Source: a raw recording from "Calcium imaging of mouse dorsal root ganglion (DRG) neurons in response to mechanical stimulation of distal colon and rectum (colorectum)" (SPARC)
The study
The authors keep mouse DRGs connected to the colorectum ex vivo, in 32–34°C Krebs solution, and image sensory neurons during distension, mucosal shear and chemical stimuli, to characterise colorectal afferents and map them across ganglia.

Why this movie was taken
It is one of many routine recordings, by ganglion and stimulus, and was not chosen for what it shows. L6 ganglion, female, 15.5 weeks, saline group. VGLUT2 neurons express GCaMP6f (brighter when calcium rises); widefield. The stimulus, inferred from the file name, is probably graded colorectal distension (15 to 60 mmHg); onset times are not recorded. "lyr1" may mean a focal layer (unsure). Few of a ganglion's neurons serve the colon. Top: fluorescence, reduced in size. Bottom: same field, aligned, each spot's rise over baseline relative to its surroundings (white 5%), smoothed; it hides field-wide changes, and movement, focus shifts or debris can light it up; rings or crescents are probably dust. 175 frames, one in 12 kept, about 0.2 s apart over about 35 s (timing from this mouse's other recordings); brief events can be missed. Scale unknown.

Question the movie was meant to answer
Do any neurons in this ganglion change calcium during the recording, and if so which, when and for how long?

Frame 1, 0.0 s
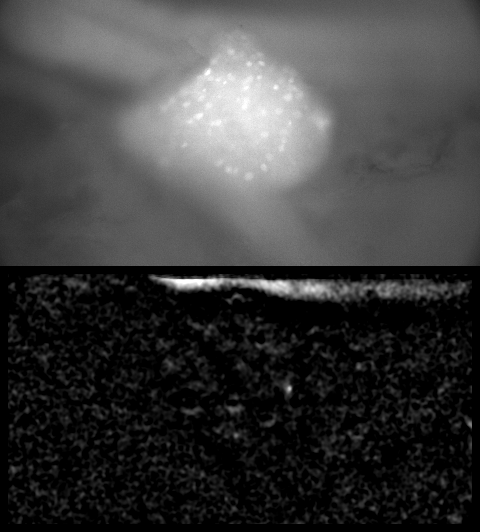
This L6 ganglion holds the cell bodies of sensory neurons whose axons run out to pelvic organs and other targets and in to the spinal cord. Each soma sits on a T-branch, so a spike from the colorectum can invade it, open voltage-gated calcium channels and brighten GCaMP6f. Single spikes may be faint, while a burst should sum into a rise that decays over a second or so. Distension would probably stretch mechanosensitive endings in the gut wall; since few somata here serve the colon, any response should be sparse, with higher-threshold afferents joining only at higher pressure.

The ganglion now looks largely quiet. Dozens of somata stand out over a diffuse glow from out-of-focus neurons and axons, but their brightness mostly reflects resting calcium, reporter level and focal depth, not firing. The rise map shows one compact spot inside the ganglion, roughly over a small soma on its flank. That neuron may already have raised calcium, perhaps spontaneously, but a slight shift of a bright cell could look the same; only its time course can decide. The long band lies outside the ganglion along the tissue at the field's edge, and probably reflects movement. Nothing yet shows whether distension has begun.

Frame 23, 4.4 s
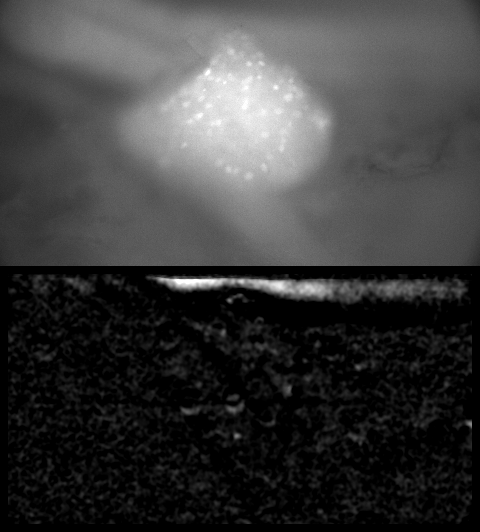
No distension-driven volley appears during these four seconds, and the ganglion itself lies still. Dozens of somata keep their resting glow, with two exceptions.

The small flank soma holds its signal, about 8% above its surroundings, for roughly three seconds, then falls to about 5.5% by 4.4 s. It dims in the raw fluorescence too, while neighbouring somata keep their brightness and position, so a change of focus is unlikely. The cell was probably firing before recording began. A brief burst should fade within a second or so, so this plateau and slow decline would need continued low-rate firing, or slow clearance by pumps and mitochondria.

A small soma in the middle of the ganglion gives a brief transient near 3.6 s, about 2% high and mostly gone within half a second, as one spike or a very short burst would produce. It is close to the noise, so this is probable rather than certain.

The paired crescents and the edge band persist without a transient's decay, which fits fixed dust and the field's border rather than firing cells.

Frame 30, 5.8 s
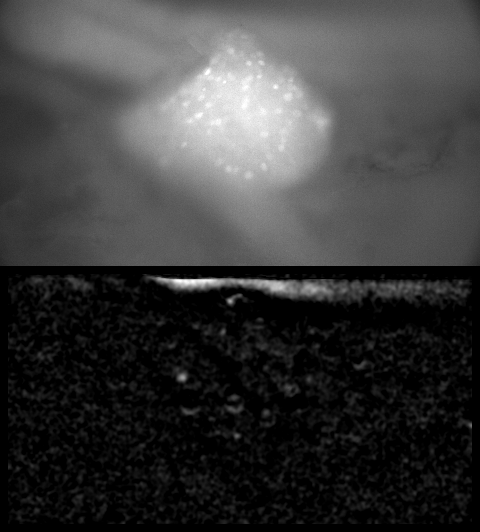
One neuron on the opposite flank from the earlier candidate now probably raises its calcium, the best sign of firing so far. Its rise signal emerges faintly at about 4.8 s, strengthens over roughly half a second and still holds at 5.8 s, as a compact, soma-sized spot rather than a crescent. GCaMP6f would jump faster after one brief burst, so this gradual build-up suggests repeated spikes adding calcium through voltage-gated channels faster than pumps remove it. Its raw brightness barely changes, so the rise is only a few percent; a local focus shift is less likely but not excluded.

A second soma, deeper in the ganglion, shows a much fainter rise from 5.6 s, still too weak and close to crescent-shaped to call. The first candidate keeps fading. With most neurons silent, this is sparse activity that could be spontaneous or the start of a low-threshold response; without a known onset, distension cannot be credited.

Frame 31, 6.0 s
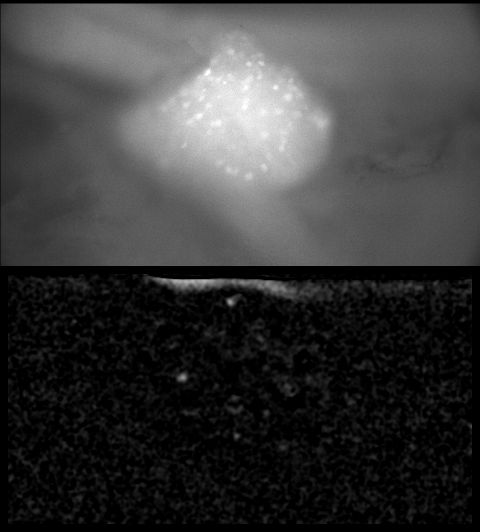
The whole ganglion is suddenly pulled out of its resting position between 5.8 and 6.0 s, the first such jump in the recording. It shifts by just under 1% of the field width, and the edge band and crescents weaken together because the tissue has moved relative to the fixed field border and dust. A distending colorectum could tug the ganglion through its nerve like this; without a pressure trace, perfusion or handling cannot be excluded.

No afferent has visibly answered yet. That is expected within 0.2 s, because spikes must reach the soma and add up calcium before GCaMP6f brightens.

The opposite-flank neuron stays raised through the jump, its compact signal dimming only slightly. Its rise began about a second before the tissue moved, so neither the movement nor a stimulus starting now can have caused it. Ongoing firing is the likelier explanation. The spot at the ganglion's tip becomes more compact but keeps a tail and changes just as the tissue moves, so it is not yet a convincing neuron.

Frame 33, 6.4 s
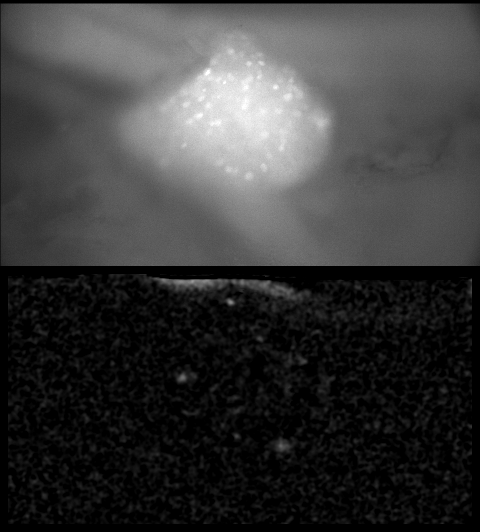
A neuron near the ganglion's wide shoulder probably begins to fire just after the tissue jumps. Through 6.0 s its soma cannot be told from its surroundings; it stands about 1% above them at 6.2 s and 3% at 6.4 s, still too recent to show well in the smoothed rise map. The ganglion meanwhile holds its new position, so calcium building up over successive spikes explains this growth better than displacement. If the jump marks the colorectum being stretched, this would be a mechanosensitive afferent answering it, though the stimulus itself is not visible.

A broad patch near the border, where the ganglion narrows into the nerve trunk, also emerges between 6.0 and 6.4 s. In the fluorescence it gains only about 1%, little more than noise, and no sharp soma appears. It could be a cell below focus or a focus change made by the jump.

The opposite-flank neuron stays raised but dimmer. Having started before the jump, it looks like separate ongoing activity.

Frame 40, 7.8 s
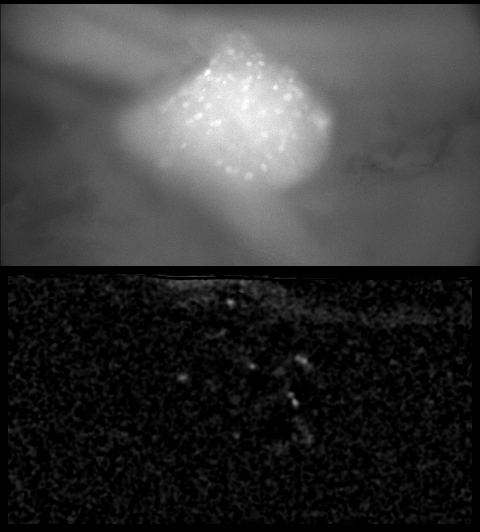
The shoulder neuron now gives the first afferent response that follows the ganglion's displacement. It forms the brighter part of the compact pair and climbs to nearly 6% above its surroundings by about 7.2 s, holding this to 7.8 s. The tissue jumped in a single step at 6.0 s and has scarcely moved since, so a rise that keeps growing for another second fits calcium accumulating during repeated spikes. It also appears in the raw fluorescence as a new soma-shaped spot, while its neighbours keep their brightness. If the jump marks gut distension, this is a candidate low-threshold afferent.

The elongated signal on the same flank, which rises from about 6.6 s, lies on the rim of an already bright soma. It may be a second responder, but a small displacement of that cell would look similar.

The small mid-ganglion soma becomes active again from about 7.2 s. The opposite-flank neuron dips near 7.2 s and partly returns, as irregular ongoing firing could produce. The patch near the nerve trunk breaks up and stays unconvincing.

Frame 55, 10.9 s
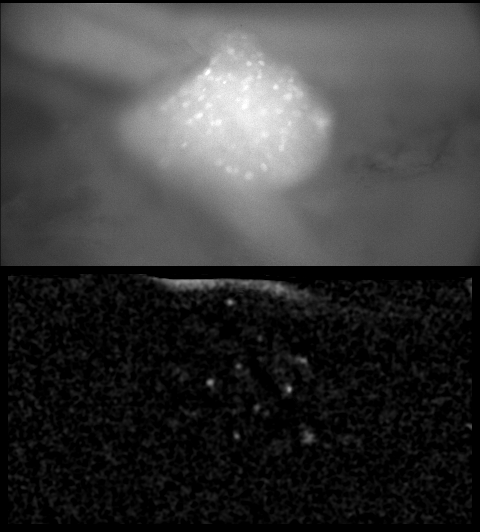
The shoulder neuron's response now fades while a different neuron close by begins to rise. The shoulder cell declines from nearly 6% at 7.8 s to about 3% by 10.5 s although the ganglion holds its position, as an afferent adapting to a held stretch would do. At 10.9 s the edge band flares because the ganglion moves partway back toward rest. It has been displaced for about 5 s, the length of each distension step in this group's published protocol (PMC6513768), which makes a first distension step a reasonable inference.

The second neuron is the flank soma that was raised at the start. It climbs from about 8.7 s, so the apparent streak is two neighbouring somata changing in opposite directions, not one sliding through focus. Its rise starts mid-step, which argues against a simple stretch response.

The opposite-flank neuron fades by about 10 s. The mid-ganglion soma peaks near 8.0 s, at about 2.5%, and is back to baseline within a second. Another spot inward of the fading neuron jumps only as the tissue moves at 10.9 s and is less secure.

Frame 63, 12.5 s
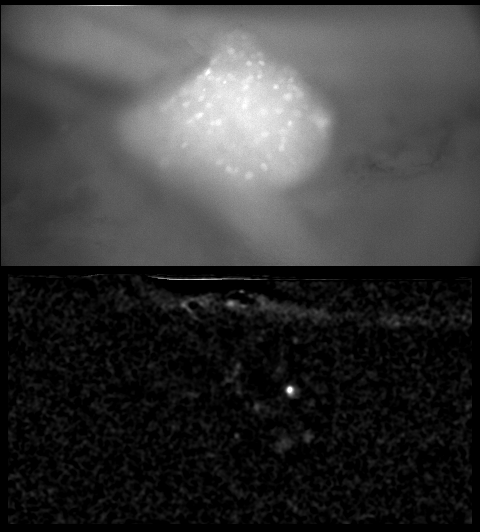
The flank soma, the one already raised at the start, reaches the strongest calcium signal so far. It climbs steadily from about 7.5% above its surroundings at 10.9 s to 12% at 12.5 s and clearly brightens in the raw fluorescence, where it was scarcely visible at 8 s. This growth over nearly four seconds needs continued firing, with calcium entering faster than pumps clear it. It began before the latest tissue movement and passes through it without a break, so movement is not its cause. Nor does the rise start with a displacement, so it looks like ongoing activity rather than a stretch response.

The shoulder neuron behaves differently. After the ganglion moved back at 10.9 s, its signal sinks to background by about 12 s, as pumps would clear calcium once firing stopped.

Between 12.3 and 12.5 s the ganglion is pulled away again, slightly farther than before, so the edge band collapses and rings appear. This comes about 6.5 s after the first jump and probably marks a second distension step. No afferent has had time to answer it.

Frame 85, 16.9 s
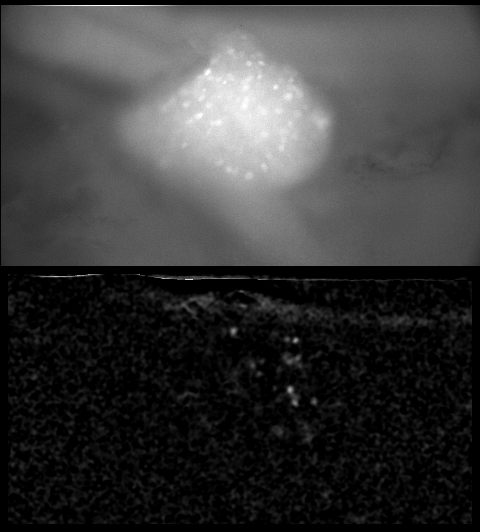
Several afferents now answer the second displacement, and more than answered the first. The shoulder neuron returns within about 0.8 s, to more than 5% above its surroundings, and stays there. It is the soma-sized spot that appears beside the strong flank neuron, with a weaker spot just outward of it. The soma just inward of the tip, silent during the first displacement, starts rising by 12.7 s, builds unevenly and peaks near 16 s, about 6% above its resting level, before falling back by 16.9 s.

The ganglion keeps one position from 12.5 s to almost 17 s, so a signal that builds over three seconds and then falls cannot be simple displacement. Recruitment of new cells by a second, presumably higher distension pressure fits better: low-threshold afferents fire at each step, while higher-threshold ones join later. The pressure is inferred, not recorded.

The strong flank neuron follows its own course, declining unevenly from 12% to 7%, as falling low-rate firing would allow. Another small flank soma gains slowly throughout.

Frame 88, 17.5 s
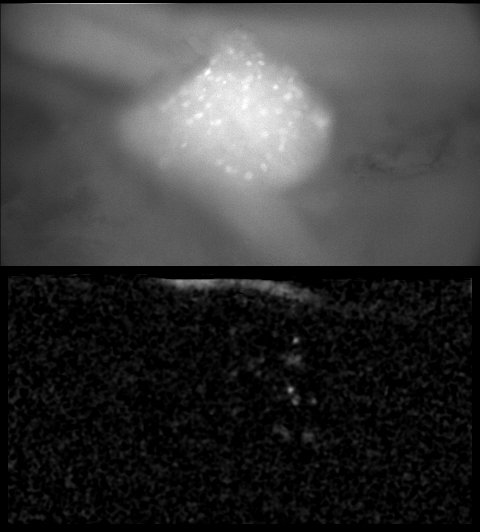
The second probable distension step now ends, and the neurons it drove begin to quieten. The ganglion moves partway back toward rest between 17.3 and 17.5 s, so the edge band reorganises and the rings fade.

The tip soma was already falling before this movement and is near its resting level by 17.5 s. Its decline over about a second and a half fits the end of a burst, with pumps clearing the soma's calcium; the shift may add only to the last part. The shoulder neuron has dimmed only slightly, from about 5% to 4%, so its calcium outlasts the first moments of the return, as clearance that takes longer than the movement would do.

The strong flank neuron stays near 7% through the shift, consistent with ongoing low-rate firing that does not depend on the ganglion's position. A small soma farther toward the tip on the same flank also holds. Broad faint rises along that flank may be out-of-focus somata. No new neuron clearly switches on.

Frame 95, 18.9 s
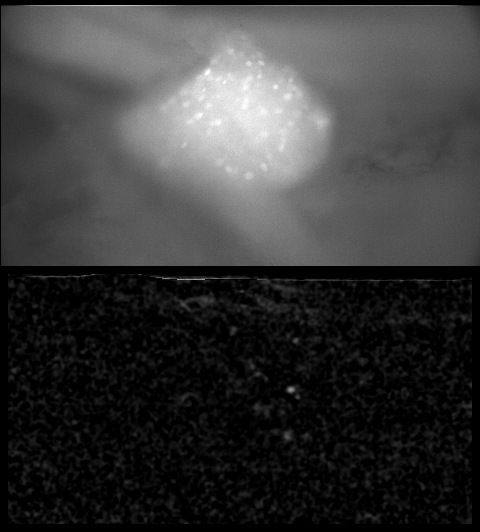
The shoulder neuron is clearing the calcium it gained during the second displacement. Between 17.5 and 18.7 s it falls from about 4% to 1.5% above its surroundings while the ganglion stays put, so this decline reflects clearance after firing slows, not movement. It is the clearer of the two close neighbours that fade beside the strong flank neuron.

The strong flank neuron itself still holds near 7%, more than six seconds after its peak began to build. Its independence from the ganglion's position supports real calcium, kept up by low-rate firing or cleared slowly.

Farther toward the tip on the same flank, one small soma reaches its peak near 18.1 s after a slow climb of several seconds, then dims. It rose straight through the return movement, so it too looks unlinked to the displacements. The mid-ganglion soma gives another brief transient near 18.3 s, gone by 18.9 s.

At 18.9 s the edge band collapses as the ganglion is pulled away a third time, again about 6.5 s after the previous jump.

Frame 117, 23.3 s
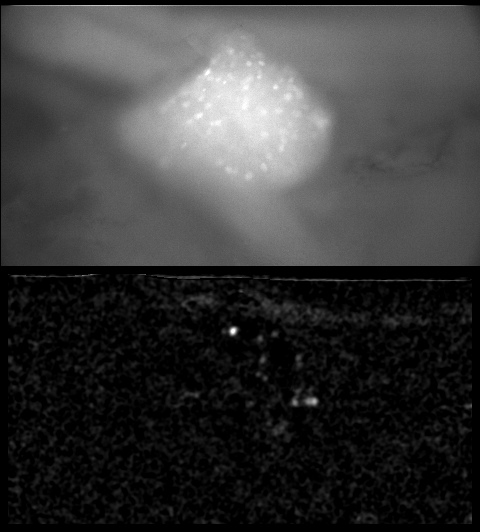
A group of afferents responds together to the third displacement, and distension of the colorectum is the best explanation. The ganglion is pulled away at 18.9 s and then keeps its position. The shoulder neuron rises within about 0.4 s to more than 5% above its surroundings and holds. The tip soma climbs more slowly, over about 1.4 s, and stays high but uneven, as bursts of spikes would make it. One soma in mid-flank gains about 2%, and at the outer shoulder a signal that was barely present before grows through the step. Most neighbouring somata do not change, which a common focus shift would not explain.

The jumps recur about 6.5 s apart and last about 5 s, matching the published series of 5 s distension steps (PMC6513768). In another distension recording of this ganglion the same shoulder and tip neurons follow the same rhythm, whereas during mucosal shear they do not. More neurons joining at later steps fits recruitment by rising pressure, although no pressure trace confirms it.

The strong flank neuron keeps fading gradually, without a break at the jump, as an independently active cell would.

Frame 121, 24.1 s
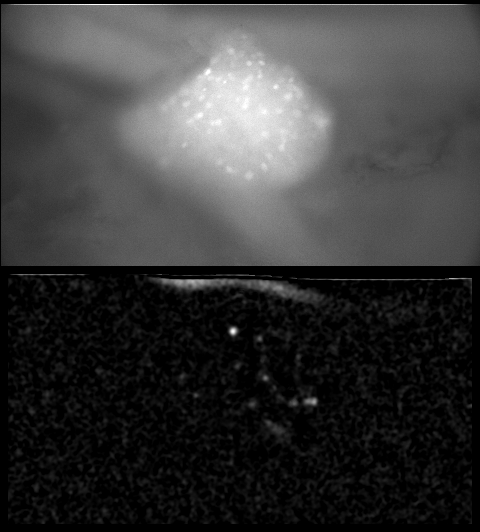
The afferents that answered the third displacement are still raised as the stimulus probably begins to end. The ganglion starts moving back at about 23.9 s, so the diffuse band outside it fades and the edge band returns. The shoulder and tip neurons remain near 5% and 4% above their surroundings at 24.1 s. The tip soma has held its rise, unevenly, for more than four seconds, which needs continued firing.

The outer shoulder signal also persists, only slightly dimmer. The mid-flank spot that sharpens is a soma whose brightness had already been raised since the jump, and the fainter one deeper in the ganglion had been building over the previous few seconds. Both therefore look like additional recruited afferents rather than cells slipping through focus, though the deeper one is weak.

The strong flank neuron stays low. It had been declining steadily since its peak, so slow clearance or falling firing explains its loss without any focus change.

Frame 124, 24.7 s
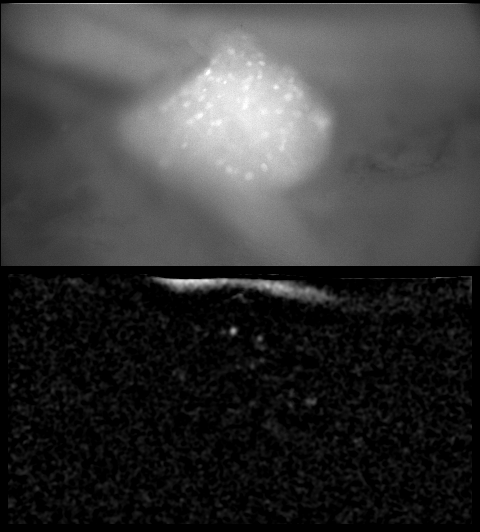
The recruited afferents fall quiet together as the third displacement ends. Between 24.1 and 24.7 s the shoulder neuron drops from about 5% to 3% above its surroundings, the tip soma from 3.5% to about 1%, and the mid-flank and outer shoulder somata dim with them. The ganglion moves back toward rest over the same half-second, so the edge band thickens.

A shared decline is what unloading the gut wall should produce: mechanosensitive endings stop firing at once, and pumps then lower calcium in every responding soma. Movement adds some of the change, but most somata in the ganglion keep their brightness through it, so the loss is confined largely to the cells that had risen. That selectivity supports afferent silencing over a general focus shift.

The tip soma remains the brightest in the rise map and compact, as expected if it had been among the most active. No new neuron switches on.

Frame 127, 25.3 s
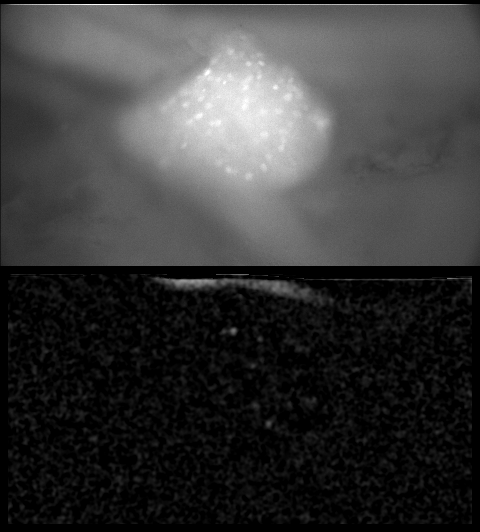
The responding neurons keep clearing calcium after the third displacement has ended. The tip soma falls from about 1.2% above its surroundings at 24.7 s to nothing measurable by 25.1 s, and the shoulder neuron from 3% to 2%. The ganglion hardly moves over most of this interval, so pumps removing calcium after the spikes stop explain the decline well. The outer shoulder and mid-flank somata return close to their resting levels too. The shoulder neuron does not, so it may still fire slowly between stretches, or clear more slowly.

The small spot nearer the tip that rises at 24.9 s and is nearly gone by 25.3 s is the mid-ganglion soma seen earlier. Its short, repeated transients, out of step with the displacements, suggest ongoing low-rate spiking in a neuron not driven by the stretch.

A compact spot deeper in the ganglion appears at about 25.0 s and persists; it is too faint to separate a few spikes from a soma coming into focus. At 25.3 s the edge band begins to dim as the tissue starts to move again.

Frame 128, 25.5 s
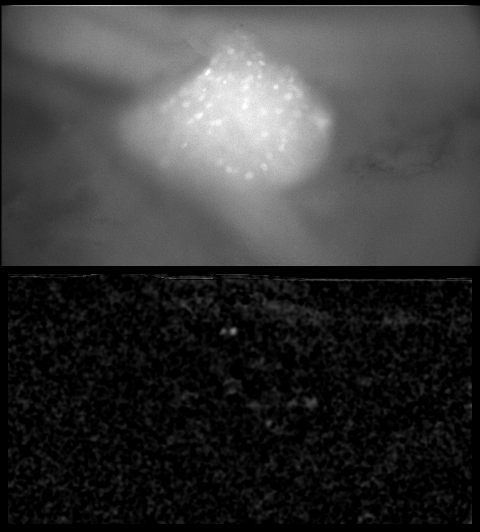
The ganglion is pulled away a fourth time, about 6.5 s after the previous jump, and the first afferents are just beginning to respond. The edge band collapses into a haze outside the ganglion and faint arcs appear because the tissue slides relative to the field's border and fixed dust.

The irregular patch toward the wide shoulder brightens in the same step. It lies over the shoulder somata that rose during the earlier displacement, and each gains about 1% above its surroundings within 0.2 s. This could be the first calcium entry of a new response, but so small a change made during the movement cannot be told from displacement in one frame.

The tip soma stops declining and keeps a faint companion. It has not yet risen in the raw fluorescence, in keeping with its slower build-up last time. The regular spacing of the jumps favours a timed stimulus over random drift, so another distension step is probable.

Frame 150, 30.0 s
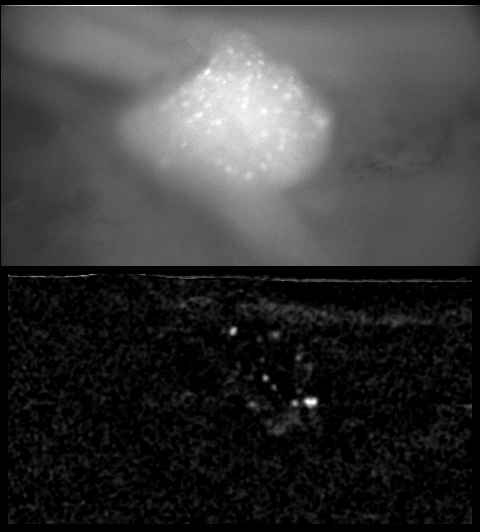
The fourth displacement brings the largest afferent response of the recording, probably to the highest distension pressure. Some eight to ten somata are raised together. The shoulder neuron reaches 6 to 7% above its surroundings within about half a second and holds. The outer shoulder signal builds over three seconds to about 4%, stronger than at the third displacement, and a mid-flank soma roughly doubles its earlier gain. Weaker cells deeper in and toward the tip also join.

The ganglion occupies nearly the same position as during the second and third displacements, yet the outer neuron is almost silent in the second, modest in the third and strong now. Position alone cannot grade a signal this way; recruitment of higher-threshold afferents as pressure rises can. The low-threshold shoulder cell, by contrast, changes little between steps.

The tip soma peaks near 26.8 s, falls to near its resting level by 28.2 s and recovers within a second, with no tissue movement, so it probably fires in bursts separated by a pause. The dozens of other somata stay steady, as expected where few neurons serve the colon.

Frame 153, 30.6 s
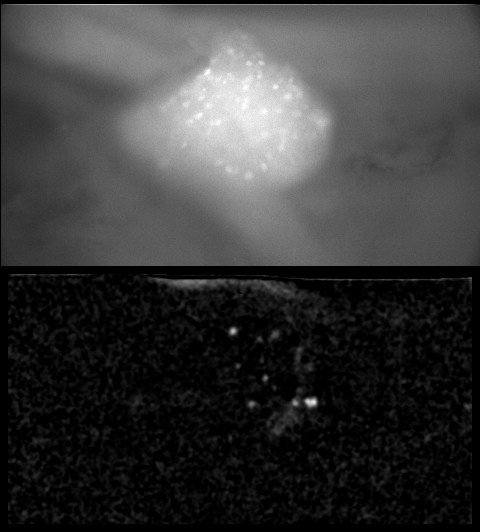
The afferents are still raised as the fourth displacement begins to end. The diffuse band outside the ganglion fades by 30.4 s and the edge band returns by 30.6 s, as the tissue takes its first step back toward rest. The outer shoulder signal is at its maximum, above 4%, at 30.4 s and has dropped to about 2.5% at 30.6 s. Part of that fast fall may be displacement, but the shoulder neuron beside it keeps about 5%, so the two cells are not simply following the tissue.

The outer signal separates into two lobes. The outward lobe had already begun to rise during the second displacement, before the inward one, so these are probably two touching somata with different thresholds rather than one displaced cell.

The mid-flank soma stays close to its peak, and the tip soma dims modestly. Together these cells probably still carry the last of the distension response. No new neuron switches on.

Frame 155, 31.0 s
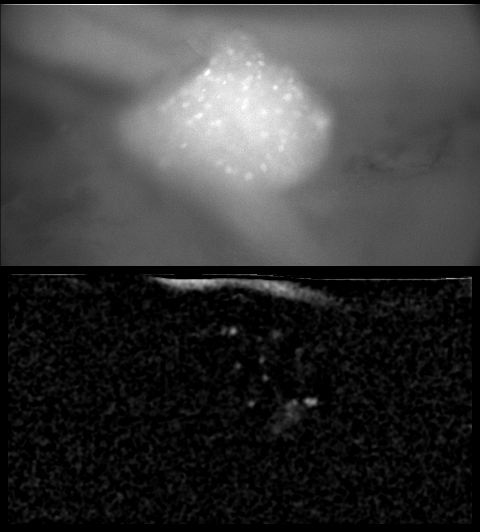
The distension-driven afferents start to fall quiet together as the ganglion returns toward rest. From 30.6 to 31.0 s the outer shoulder pair falls from about 2.5% to 1.6% above its surroundings, the shoulder neuron beside it from 5% to 4%, and the mid-flank soma gives up a small part of its gain. The tip soma dims as well. The edge band thickens over the same steps, repeating the sequence after the third displacement.

Unloading the colorectum should both release the nerve, letting the ganglion move back, and relieve the stretched endings, so movement and silencing are expected together. The ganglion's position is constant between 30.6 and 31.0 s, yet the responding cells still dim, which favours pumps clearing calcium after spikes stop.

A faint companion reappears beside the tip soma, as it did late in the third displacement. It is too weak to tell a second neuron from the displaced edge of the first.

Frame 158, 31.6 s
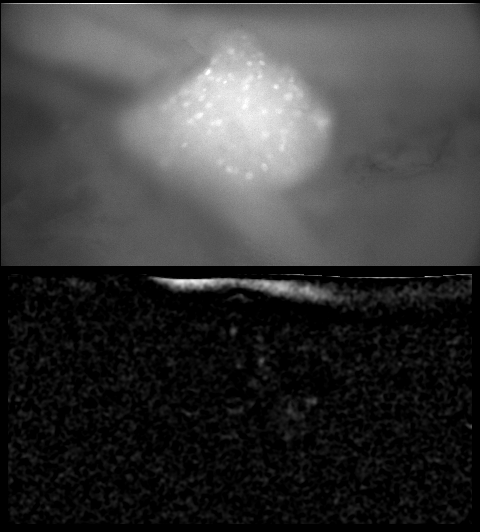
The ganglion reaches its resting-side position by about 31.2 s, and the responding afferents go on losing calcium after it has stopped. Between 31.0 and 31.6 s the outer shoulder pair falls to within about 0.5% of its surroundings, the shoulder neuron from 4% to 2.6%, and the mid-flank soma by another 1%. The tip soma is close to background. A decline that outlasts the movement fits pumps clearing calcium in several neurons whose firing ended at about the same moment, as when the gut wall is unloaded.

The cells do not fall identically. The outer somata fade almost fully, whereas the shoulder neuron keeps some of its rise, as it did after the second and third displacements. Residual low-rate firing or slower clearance in that cell would explain this.

The thickened edge band and thin arc show only where the tissue now lies. One mid-ganglion spot roughly holds, too faint to interpret. No new neuron switches on.

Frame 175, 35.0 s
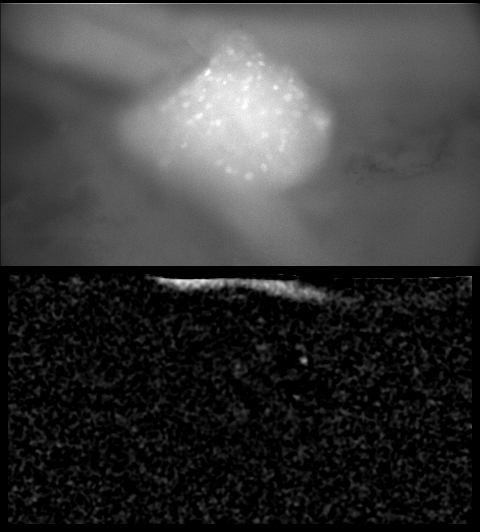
The ganglion ends with the distension-driven neurons nearly silent and no fifth displacement. The mid-flank soma finishes clearing by about 32.8 s and the tip soma, after a brief rise near 32.5 s, returns to rest by about 34 s. Both do so while the tissue is almost still. The shoulder neuron disappears from the rise map but keeps about 2 to 3% above its starting level, perhaps through slow firing.

One small site on the flank then brightens from about 2% to 5% above its surroundings between 34.2 and 34.6 s and stays up to 35.0 s. A short burst would do this, and the same site was raised around 7 to 10 s. It lies on the rim of a brighter soma and the tissue shifts slightly at 34.6 s, so movement may contribute, and no decay is recorded.

Overall, the shoulder, tip and outer shoulder neurons are the likely colorectal afferents, because they followed four regular displacements. The flank neuron that peaked at 12.5 s and the opposite-flank neuron that rose at 4.8 s were active on their own schedules.

